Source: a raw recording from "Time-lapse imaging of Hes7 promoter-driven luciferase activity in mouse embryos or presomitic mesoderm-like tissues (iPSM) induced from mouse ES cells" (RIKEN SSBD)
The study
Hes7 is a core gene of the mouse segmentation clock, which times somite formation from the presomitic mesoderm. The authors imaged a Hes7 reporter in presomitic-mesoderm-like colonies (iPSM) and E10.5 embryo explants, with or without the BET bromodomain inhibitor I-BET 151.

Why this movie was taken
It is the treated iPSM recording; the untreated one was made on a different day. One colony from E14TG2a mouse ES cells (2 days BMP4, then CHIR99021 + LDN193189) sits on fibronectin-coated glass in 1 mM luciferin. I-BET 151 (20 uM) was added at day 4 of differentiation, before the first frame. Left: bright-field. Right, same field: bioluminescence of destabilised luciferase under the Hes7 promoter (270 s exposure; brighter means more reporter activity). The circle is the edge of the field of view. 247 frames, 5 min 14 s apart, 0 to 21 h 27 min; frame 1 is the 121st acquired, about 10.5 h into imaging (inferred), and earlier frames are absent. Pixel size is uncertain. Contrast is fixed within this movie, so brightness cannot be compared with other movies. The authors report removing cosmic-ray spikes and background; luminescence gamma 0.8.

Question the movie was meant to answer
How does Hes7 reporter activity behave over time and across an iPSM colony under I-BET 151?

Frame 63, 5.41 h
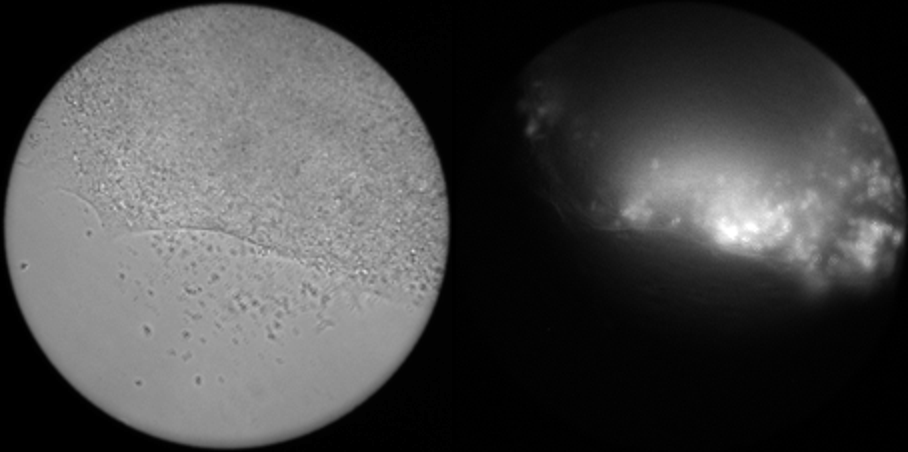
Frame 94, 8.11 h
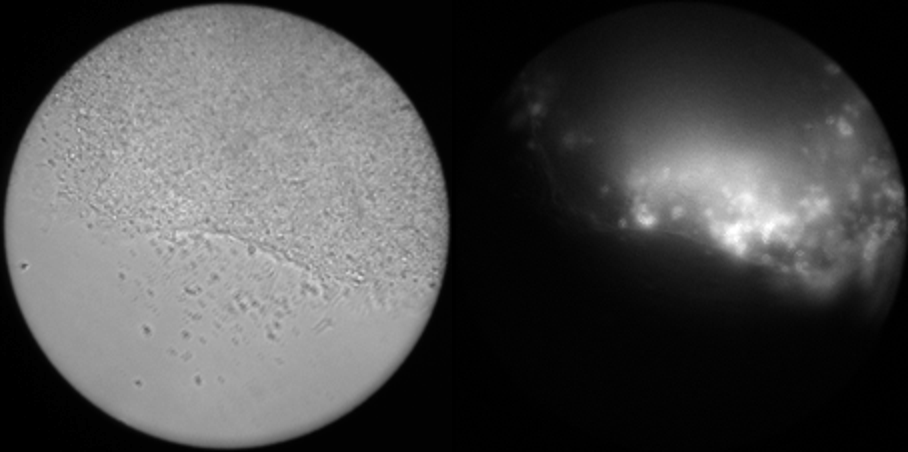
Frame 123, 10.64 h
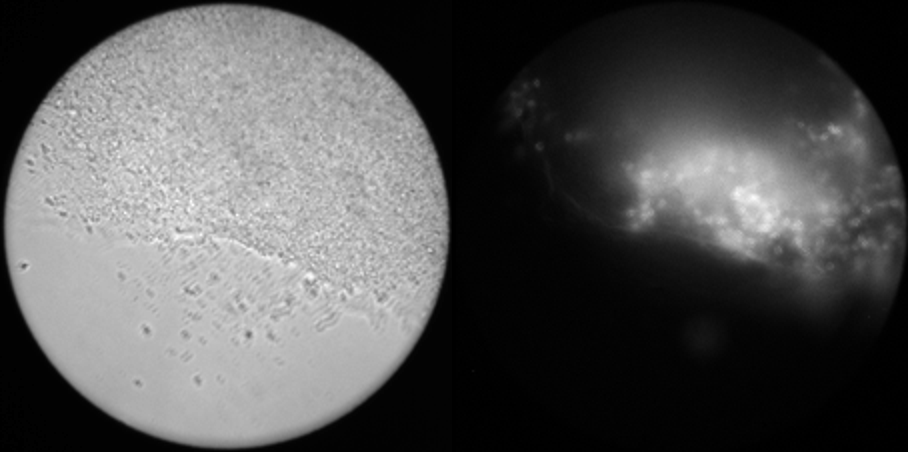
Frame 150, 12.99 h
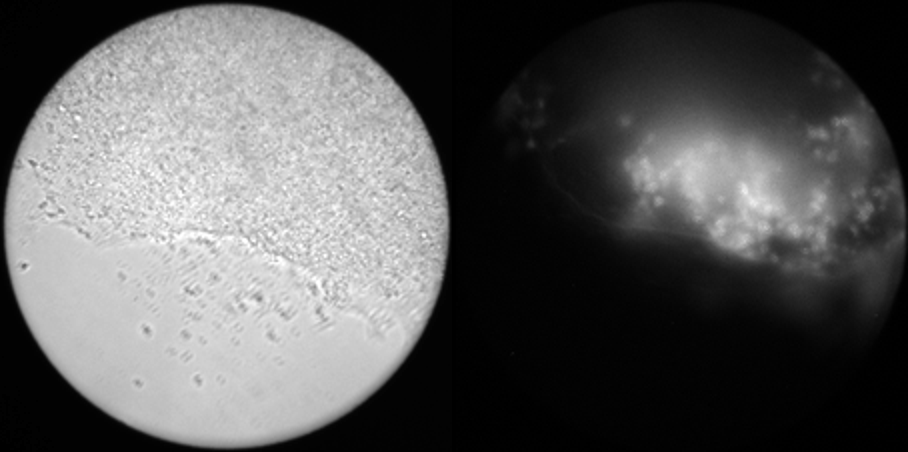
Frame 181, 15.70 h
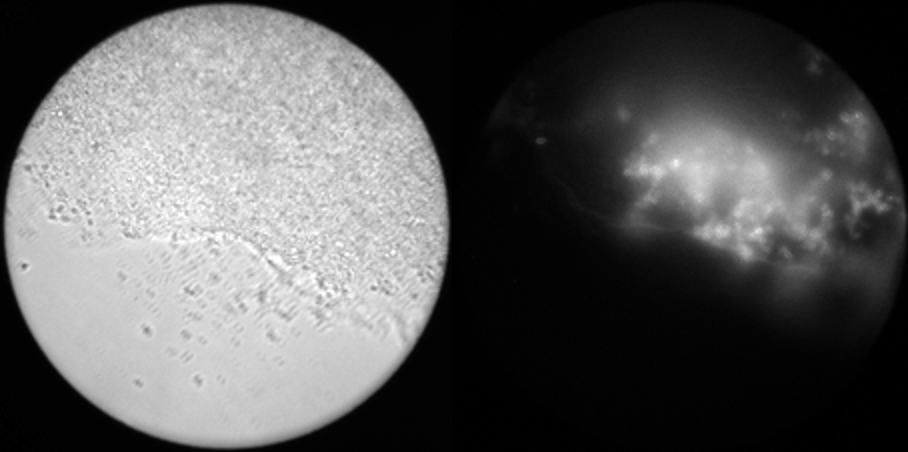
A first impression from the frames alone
A weak Hes7 rhythm survives BET inhibition and becomes more regular and slightly slower with time. The brightness-series maxima in the notes fall near 4.6, 7.2, 9.2, 11.7, 14.5, 17.3 and 20.1 h. Intervals run 2.6, 2.0, 2.5, 2.8, 2.8 and 2.8 h, and swings go from about 4% (9.2 h) to about 9-12% later. A simply poisoned clock should decay. Here the shared pulse becomes steadier after more than 20 h in drug, so cells may be re-synchronising, adapting to I-BET 151, or losing a steady background. The slight lengthening could be drug, PSM maturation (the clock slows in anterior PSM) or chance with so few cycles.

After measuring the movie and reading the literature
Weak local rhythm may survive clock-blocking drug
In one mouse stem-cell tissue treated with a drug reported to block the body-segment clock, a small patch seems to keep a weak rhythm of about two to three hours, but the apparent steadying and slowing of that rhythm are no more than chance could give.

The claim that the rhythm grows steadier and slower fails the test it most needs. I took the best-looking patch from surrogate movies as one does from the real one. Late regularity as good as the real patch's arises in 28% of them, and a lengthening of at least 0.36 h in 28%. What remains is a weaker statement: in one treated colony, more tissue is rhythmic than chance predicts.

The segmentation clock normally makes presomitic cells switch Hes7 on and off together. The paper that matches this movie says I-BET 151 blocks the travelling waves, while expression is 'still fluctuating' but 'rather steady' across the population.

The listed peaks exist, within about 0.4 h, in fixed regions of the right deep tissue. All seven and no others appear in 76 of 363 overlapping regions. Swings are mostly 3-6%, not 9-12%. Rhythmic tiles number 23 of 114 against 6% expected (p=0.007), yet only 1 of 114 passes a family-wise threshold. The untreated colony passes the same test easily, with about three times the tile amplitude.

The best patch has fitted periods of 2.34 h, then 2.74 h. Those values hold without gamma correction and in tracked tissue, and change little after division by the surroundings or the whole field. So camera gain and gamma did not make the rhythm. Scattered light could still have enlarged it: the ring around the patch shows similar periods, and luminescence contrast correlates at -0.43 late. Each panel is a single blurred projection through thick tissue, background removal came before my measurements, and the first 10.5 h are missing, so onset under drug cannot be judged.

Elsewhere the pattern does not hold. Fit quality rises in 39% of 129 patches. Phase agreement across the colony is best at 4-6 h and low from 8 h; inside the right deep area it partly returns without exceeding its early value. At nominally matched times, lengthening is as common untreated (29% of 79 patches) as treated (33% of 33), and slower anterior oscillation is known in iPSM. Bright-field brightness also rises by about 30% at 8-13 h.

My inference is that some tissue keeps a low-amplitude clock under BET inhibition, probability about 0.55. Cause, adaptation and single-cell behaviour are untested, and no second treated iPSM movie was available. Against the source paper, only a tentative local period is new.

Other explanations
1. Chance regularity and period change, chosen after looking (0.6 for those two features; 0.3 for the rhythm itself). For: selection-corrected p=0.28 and 28%; 1 of 114 tiles significant. Against: excess of rhythmic tiles (p=0.007), best tile p=0.03.
2. Ordinary ageing/anterior-like slowing (about 0.25 for the lengthening). For: at nominally matched times (10.5 h+) 29% of 79 untreated rhythmic patches lengthen by >=0.36 h against 33% of 33 treated; medians +0.12 and +0.16 h; anterior iPSM oscillates more slowly in PMC12516320. Against: untreated total signal does not slow late; treated start time is inferred.
3. Drug adaptation/re-synchronisation (0.07). For: partial local return of phase agreement. Against; no washout or replicate.
4. Moving cells, focus or light scatter (0.15). For: luminescence contrast (-0.43 late) and bright-field mean (-0.39) correlate; the surrounding ring shows the same periods (2.30, 2.70 h), as scatter or shared rhythm would. Against: tracking changes little; patch/ring ratio keeps the rhythm (fit 0.76, 0.96).
5. Camera or whole-field fluctuation (<0.03): left and right out of step; dividing by the total keeps the rhythm.

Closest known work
Nearest: PMC5869006 (opened): same experiment and almost certainly the same movie; blocked waves with residual fluctuation. Left as new: only a tentative local period for that fluctuation; the lengthening is not supported. Untreated iPSM periods there are mostly 150-180 min, range 140-210, so 2.34-2.74 h (140-164 min) is ordinary.
PMC12516320 (opened): Hes7 oscillation slower in anterior than posterior iPSM and slower in Cdh2 knockout; no BET inhibitor in the passages read.
Searches on BET inhibition with clock period or re-synchronisation surfaced no other direct match; titles and openings only.

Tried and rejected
Late regularity and lengthening in the best patch: my first reading, dropped after the selection-corrected test (p=0.28; 28%). Colony-wide regularisation: rejected, fit quality up in 39% of 129 patches, ROI scatter down in 58%. Colony-wide re-synchronisation: no support. Growth of swings to 9-12%: not reproduced. Camera gain: rejected. Gamma as cause: periods unchanged without undoing it. Tissue drift: tracking changed little; sampled every third frame, not independently validated. Band-passed tile periods of about 2.6 h were not used, because a 1.7-3.8 h filter tends to give them from noise. The independent-tile null of a check was replaced by one keeping correlation between tiles. Only 3 of the best 10 late patches' neighbours (x 260-280, y 120-140) fit well in both halves at 2.3-2.8 h; the other 3 of 6 have 3.6-4.0 h periods.

